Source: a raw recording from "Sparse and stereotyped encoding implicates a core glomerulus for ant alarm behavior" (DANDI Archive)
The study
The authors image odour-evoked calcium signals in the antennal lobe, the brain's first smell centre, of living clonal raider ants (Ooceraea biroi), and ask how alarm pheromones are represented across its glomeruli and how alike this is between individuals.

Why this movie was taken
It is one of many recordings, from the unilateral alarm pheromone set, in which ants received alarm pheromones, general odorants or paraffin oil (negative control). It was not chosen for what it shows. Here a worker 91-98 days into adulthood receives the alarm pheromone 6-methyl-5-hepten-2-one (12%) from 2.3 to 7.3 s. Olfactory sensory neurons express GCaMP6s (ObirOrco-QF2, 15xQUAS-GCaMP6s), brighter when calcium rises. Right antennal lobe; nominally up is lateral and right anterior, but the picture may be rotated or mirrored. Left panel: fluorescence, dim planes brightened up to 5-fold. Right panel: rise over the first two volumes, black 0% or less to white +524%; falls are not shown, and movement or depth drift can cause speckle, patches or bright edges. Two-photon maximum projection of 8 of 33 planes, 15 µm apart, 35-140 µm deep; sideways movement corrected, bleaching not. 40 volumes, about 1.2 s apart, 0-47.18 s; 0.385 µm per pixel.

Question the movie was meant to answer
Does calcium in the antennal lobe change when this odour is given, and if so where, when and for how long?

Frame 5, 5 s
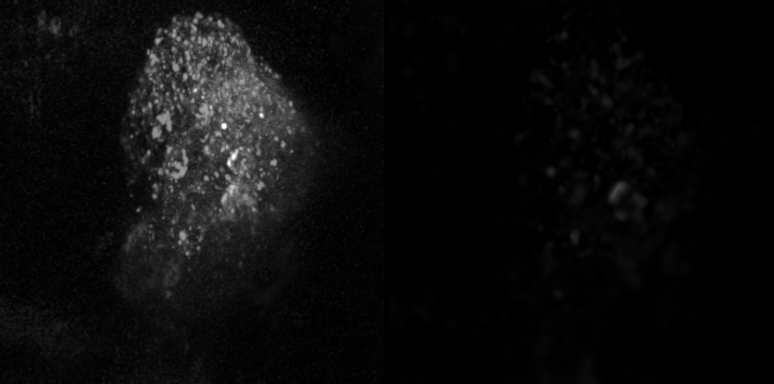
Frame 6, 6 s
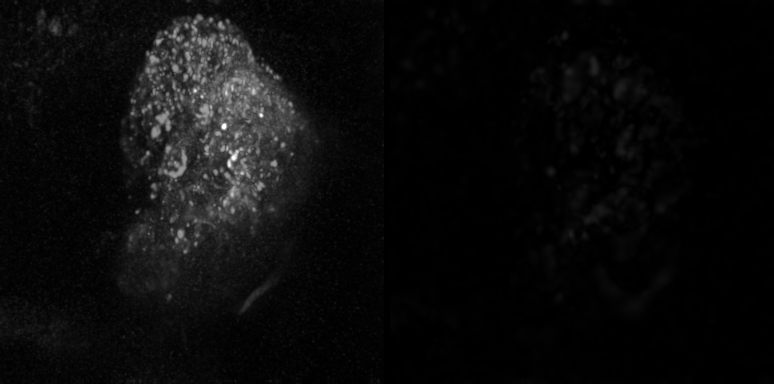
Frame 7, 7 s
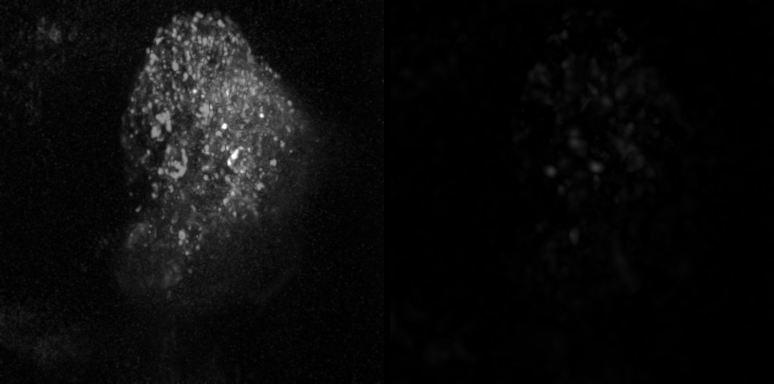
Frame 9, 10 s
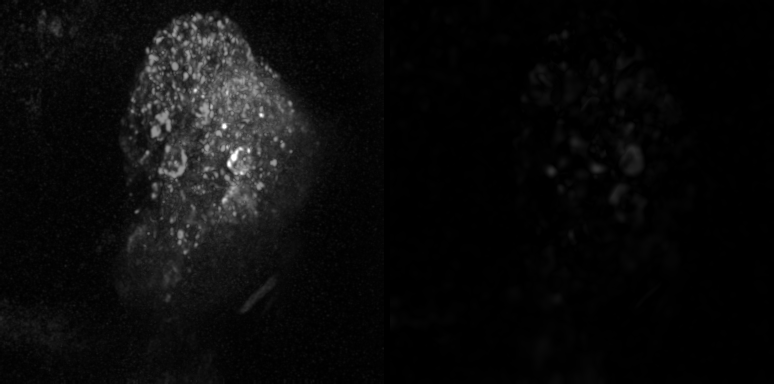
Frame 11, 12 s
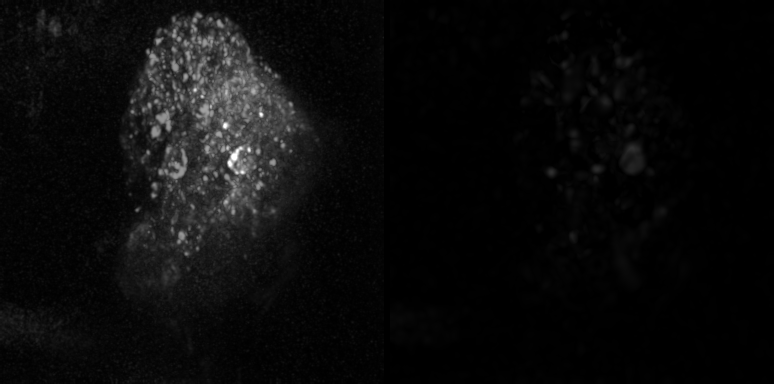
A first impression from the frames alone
One glomerulus keeps gaining calcium for more than 10 s after the alarm pheromone ends and has not recovered 40 s after it. Seen in frames: the rise is faint at 5-6 s, clear at 7-10 s, strongest around 18-21 s and about half of its peak by 45-47 s, within a stable outline. Volumes with the rod-like structure sharp, which share a similar depth, show the same smooth climb and fall. Established knowledge: GCaMP6s decays slowly, but decay alone cannot make a rise that still grows 10 s after the stimulus. Inference: the terminals are still being driven, by odorant retained on the antenna, by prolonged firing of this receptor type, or by slow local release of presynaptic inhibition. One-way depth drift could mimic part of it. My notes report a similar late onset in another trial of this ant with this odour, which makes chance drift less likely.

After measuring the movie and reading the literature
Ant alarm-smell centre brightens mostly after the puff
In one ant, the nerve endings in a single smell-processing unit brighten mostly after a five-second puff of alarm scent is due to end, in two of two trials, and stay well lit 40 seconds later, but the scent probably reaches the antenna late, so how long they outlast it is not known.

What cannot be said comes first: nobody measured the odour at the antenna in this recording, no paraffin trial was offered, and only 8 of 33 planes are available. The claim that the glomerulus gains calcium more than 10 s after the odour ends therefore stands only on the nominal clock.

What is seen: one glomerulus in the middle of the lobe brightens slowly with 6-methyl-5-hepten-2-one. It is 25% above baseline when the pulse should end (7.3 s), 48% at 9.7 s, 66% at 14.5 s, 82% at 18 s, and about 52% at the end, two-thirds of peak. None of 323 other patches of its size shows even half of its late gain. Volumes whose surroundings match closely (r 0.95) give 0.23 at 7.3 s and 0.72 at 19-22 s, so a depth change is not the main source. Growth is secure to about 14.5 s. After that the rim gains and the core does not, and one step falls in a single volume; movement may enter there.

The slow climb recurs in the same ant's other trial with this odour: 2 of 2. In that second trial, however, the glomerulus shares a slow component with the rest of the lobe, and removing it cuts the end level from 0.77 to 0.32 of peak. Another ant shows a faster rise with a plateau, through much movement; a third cannot be scored. Most of the gain after the nominal end thus holds in 3 of 3 scorable trials from 2 ants. With 4-methyl-3-heptanol this ant's glomerulus falls instead of rising, but it starts brighter, which makes that a weak control.

Why so late? The laboratory's methods describe a 3 s delay, baseline through frame 5, and a peak window of 9.7-15.7 s on this clock; clear rises here begin at 6-8 s, even in a fast trial with 4-methyl-3-heptanone, which peaks at 9.7 s and nearly recovers. I infer that the odour leaves the antenna at about 10-11 s. The secure growth then outlasts it by about 4 s. That excess and the plateau suggest lingering drive, from retained odorant or slow receptor termination; no test here separates these, and none touches presynaptic inhibition.

Flies show prolonged, odour-specific responses in sensory terminals after odour offset and receptor firing for minutes. Left as new are the ant, the alarm pheromone and the slow climb, the last confounded by delivery. The source paper was not readable; its traces were probably published. I judge this a real, repeatable event in one ant and a new case of a known kind.

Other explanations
1. Depth drift or plane switching. For: 8 of 33 planes, maximum projection; core and rim do not follow the same course (main: rim gains late; rec_15995730: core gains 0.63 to 0.77, rim 0.40 to 0.41); shared slow component r 0.52 in main, 0.81 in rec_15995730, 0.85 in rec_15994278. Against: matched volumes, patch test, two trials. As whole cause 5%; as part of growth after 15 s 40%; as part of the plateau in rec_15995730 40%.
2. Late, broad odour pulse from the delivery line, no biology: about 40%, included in the best family. For: 3 s valve delay, all clear rises late. Against: other trials on the rig rise fast, one with the same odour.
3. Sensor kinetics alone: 3%; decay cannot make a rise, and the same line peaks at 9.7 s in rec_16003749.
4. Slow release of presynaptic inhibition: about 8%; nothing here tests it.
5. Spontaneous activity: 2%; same clock in 2 of 2 trials.

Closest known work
PMC5960692 (opened, passages; nearest): Drosophila OSN axon glomeruli with on, off or prolonged courses and odour-specific post-odour responses, with a PID-checked pulse. Same kind of event; left as new here: species, alarm pheromone, slow climb; but without a PID the climb is the weak part. 
PMC4735300 (opened, passages): fly Or42b keeps firing for minutes, about 220 s with methyl propionate, after 0.5 s; odour- and receptor-specific. Explains persistence; firing is phasic first, not climbing. 
PMC11265976 (opened): same species, line and laboratory, alarm-pheromone time series in OSN terminals; other odours; no slow build-up claim in the passages read. 
PMC6581506 (opened, passages): fly OSN terminal calcium sustained during 2 min odour; not after it. 
PMC3226658 (not opened): abstract ties fly OSN terminal calcium to odour duration. 
PMC13733831 (opened, no match).

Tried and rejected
Principal-component correction: changes main little (end 0.67 to 0.68 of peak) and removes only 9% of its fast variance; lowers rec_15995730's end from 0.77 to 0.32 (counts against its plateau); fails in rec_16003749 and abolishes the signal in rec_16003089, where components carry signal or movement. Exponential decay times for 6-methyl-5-hepten-2-one (56-140 s, errors 9-33 s or more with offset) are too loose to quote. Searching for other responders with early onset gave mostly speckle-level patches (about 20% in main) whose half-rise times, 2.4-8.5 s, do not date the odour's arrival. A check crashed and was rerun. Rejected: 'half of peak', and firm growth beyond 15 s.

Could the projection have made it? The right panel takes the largest rise among 8 planes, floors falls at zero and uses a two-volume baseline, so it inflates small rises (hence no weight on 2-6 s). The left panel, not rectified, gives the same course, and matched volumes exclude plane switching as the main source. It could still shape the rim/core difference after 15 s.

